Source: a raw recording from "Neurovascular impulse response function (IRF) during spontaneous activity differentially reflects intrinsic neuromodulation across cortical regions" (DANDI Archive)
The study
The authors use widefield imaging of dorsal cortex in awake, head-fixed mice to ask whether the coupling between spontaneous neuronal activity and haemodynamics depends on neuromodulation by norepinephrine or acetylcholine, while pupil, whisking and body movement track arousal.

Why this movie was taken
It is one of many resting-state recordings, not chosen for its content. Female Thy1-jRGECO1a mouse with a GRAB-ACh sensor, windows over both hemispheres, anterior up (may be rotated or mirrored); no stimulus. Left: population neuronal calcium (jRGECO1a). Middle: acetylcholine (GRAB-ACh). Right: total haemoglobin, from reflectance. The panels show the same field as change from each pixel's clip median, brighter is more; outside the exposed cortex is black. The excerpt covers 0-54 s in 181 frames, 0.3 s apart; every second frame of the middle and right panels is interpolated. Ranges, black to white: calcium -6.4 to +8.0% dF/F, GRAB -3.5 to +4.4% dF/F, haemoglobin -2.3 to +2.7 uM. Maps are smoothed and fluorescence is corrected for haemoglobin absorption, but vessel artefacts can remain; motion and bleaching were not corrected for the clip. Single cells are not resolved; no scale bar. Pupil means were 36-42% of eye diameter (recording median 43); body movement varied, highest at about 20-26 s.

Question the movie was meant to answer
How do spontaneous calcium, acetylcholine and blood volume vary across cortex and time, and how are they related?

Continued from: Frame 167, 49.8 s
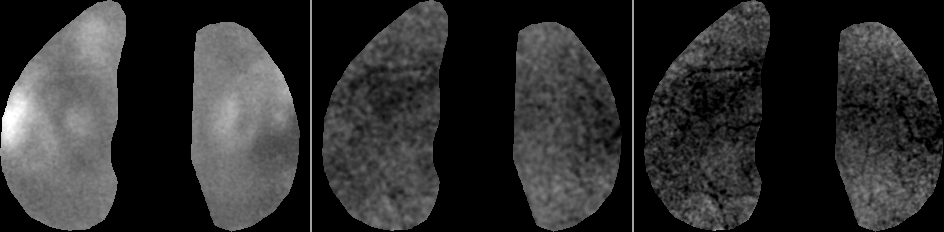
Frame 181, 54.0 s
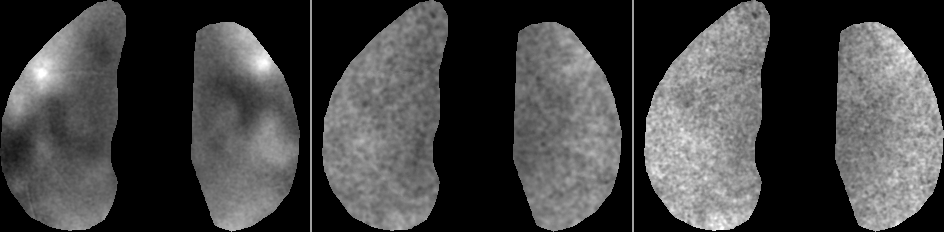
Pyramidal populations pass activity along the lateral cortex of both hemispheres and end in a mirrored anterolateral burst. The larger hemisphere's lateral cortex fires again at 50.7 s. At 51.3 s jRGECO1a rises anterolaterally on both sides while that lateral cortex is deeply quiet, and lateral foci follow at 51.9 s. By 52.5 s the same hemisphere's anterolateral and lateral cortex is suppressed, but the posterior ends activate. Both lateral margins then fire at 52.8 s, saturating in the larger hemisphere, and anterolateral foci return by 53.4 s and saturate by 54.0 s. Post-burst inhibition probably silences each site while shared thalamic or callosal drive restarts matching areas.

Haemoglobin recovers much of its loss by 50.4-51.0 s, which makes my earlier vessel recoil or constriction doubtful; movement or pulsation fits better. Its later rise, by 53.4-54.0 s, is strongest in the larger hemisphere's lateral and posterior-lateral cortex and in the smaller hemisphere's anterolateral cortex. On the lateral side that is about 1 s after the 52.8 s burst, consistent with arteriole dilation, but its breadth suggests systemic influence too.

GRAB-ACh is low through about 53.1 s and recovers by 54.0 s, so cholinergic release again did not visibly lead the earlier bursts; its parallel haemoglobin rise leaves residual absorption possible.

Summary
In this awake cortex, pyramidal populations fire in regional bursts, acetylcholine varies diffusely with overall network activity, and blood volume mixes delayed local responses with larger swings shared by the whole cortex. Calcium moved among central, lateral and anterolateral cortex, often in mirrored foci (6.9, 21.9, 46.8, 54.0 s) and sometimes in trains, as anterolaterally at 6.3-9.6 and 36.9-40.2 s. It rose almost everywhere at 10.8-12.0 s and fell almost everywhere at 14.4 s, when about 90% of cortex was quiet. Shared thalamic or callosal drive probably aligns the hemispheres, and local inhibition probably helps end bursts. The alignment sometimes failed, as at 13.5, 27.3 and 30.3 s.

GRAB-ACh rose and fell broadly over seconds, high at 10.8-12.0 and 25.8 s and low at 14.4, 18.6 and 31.2 s. Total haemoglobin rose over active cortex 0.6-2 s after firing (7.8-8.4, 22.8, 39.6, 48.0 s), as arteriole dilation would predict. Most of its variance was shared across the cortex, which often hid local responses. Movement and residual absorption limit the reading of both slower signals.

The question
Partly answered. Spontaneous calcium is regional, fast and often bilateral: opposite sites correlate strongly anterolaterally (r 0.85) and centrally (0.76) but less laterally (0.49). Acetylcholine and blood volume are mostly shared across the cortex (about 90 and 80% of their smoothed variance, against 44% for calcium). In other mice too, haemodynamics combine a local part with a large global part linked to arousal (PMC4922613).

Once the shared part is set aside, local blood volume follows local calcium by about 0.6-1.2 s (mean r 0.46, chance below 0.1), clearest anterolaterally and centrally, present laterally, and weak in parts of posterior cortex. Single events still fail, as after 16.8 s. For the cortex as a whole, calcium predicts blood volume less well (r 0.40).

Acetylcholine follows cortex-wide calcium within 0.6 s (r 0.65, chance up to about 0.32), closely in the first half and weakly later. Exceptions include 18.3-19.5 and 41.4 s, and it does not track individual bursts. GRAB-ACh and haemoglobin also move together (r 0.75), and even their regional patterns agree (0.73), so part of the GRAB-ACh signal is probably residual absorption. They diverge at 10.2-10.8 and 26.4 s. The calcium relation survives allowance for haemoglobin (partial r 0.59). The movie cannot show whether acetylcholine controls coupling, and norepinephrine was not shown.

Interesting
1. Repeated or sustained firing gave the clearest blood-volume rises (anterolateral 7.8-11.4 and 39.0-40.2 s, posterior 40.2-40.8 s), whereas an isolated burst at 16.8 s gave none. Vessels may integrate activity over seconds; in other awake mice, blood-volume signals follow slow firing through a filter about 3 s wide (PMC9235295). Confidence is moderate, because burst length and region are confounded. Stimulating one area optogenetically with single pulses and trains would separate them.

2. Lateral cortex is the least synchronised between hemispheres, with one margin firing while its counterpart is silent (33.0, 40.8, 49.8 s). In other awake mice, whisking lowers callosal activity and interhemispheric correlation in barrel cortex (PMC8253780); if these margins include whisker cortex, brief whisking could explain the splits. I am fairly sure of the asymmetry, but not of its cause. Frame-by-frame whisker tracking and callosal silencing would test it.

3. The broadest pause (14.4 s) coincided with the lowest acetylcholine, and the broadest activation (10.8-12.0 s) with sustained high acetylcholine. Basal forebrain cholinergic axons carry a signal common to the dorsal cortex in other work (PMC10238096), so release and network activity may rise together. Confidence is low to moderate: the relation weakened later, the 41.4 s pause broke it, and both signals pass through haemoglobin correction. A binding-dead sensor control and basal forebrain stimulation would test it.

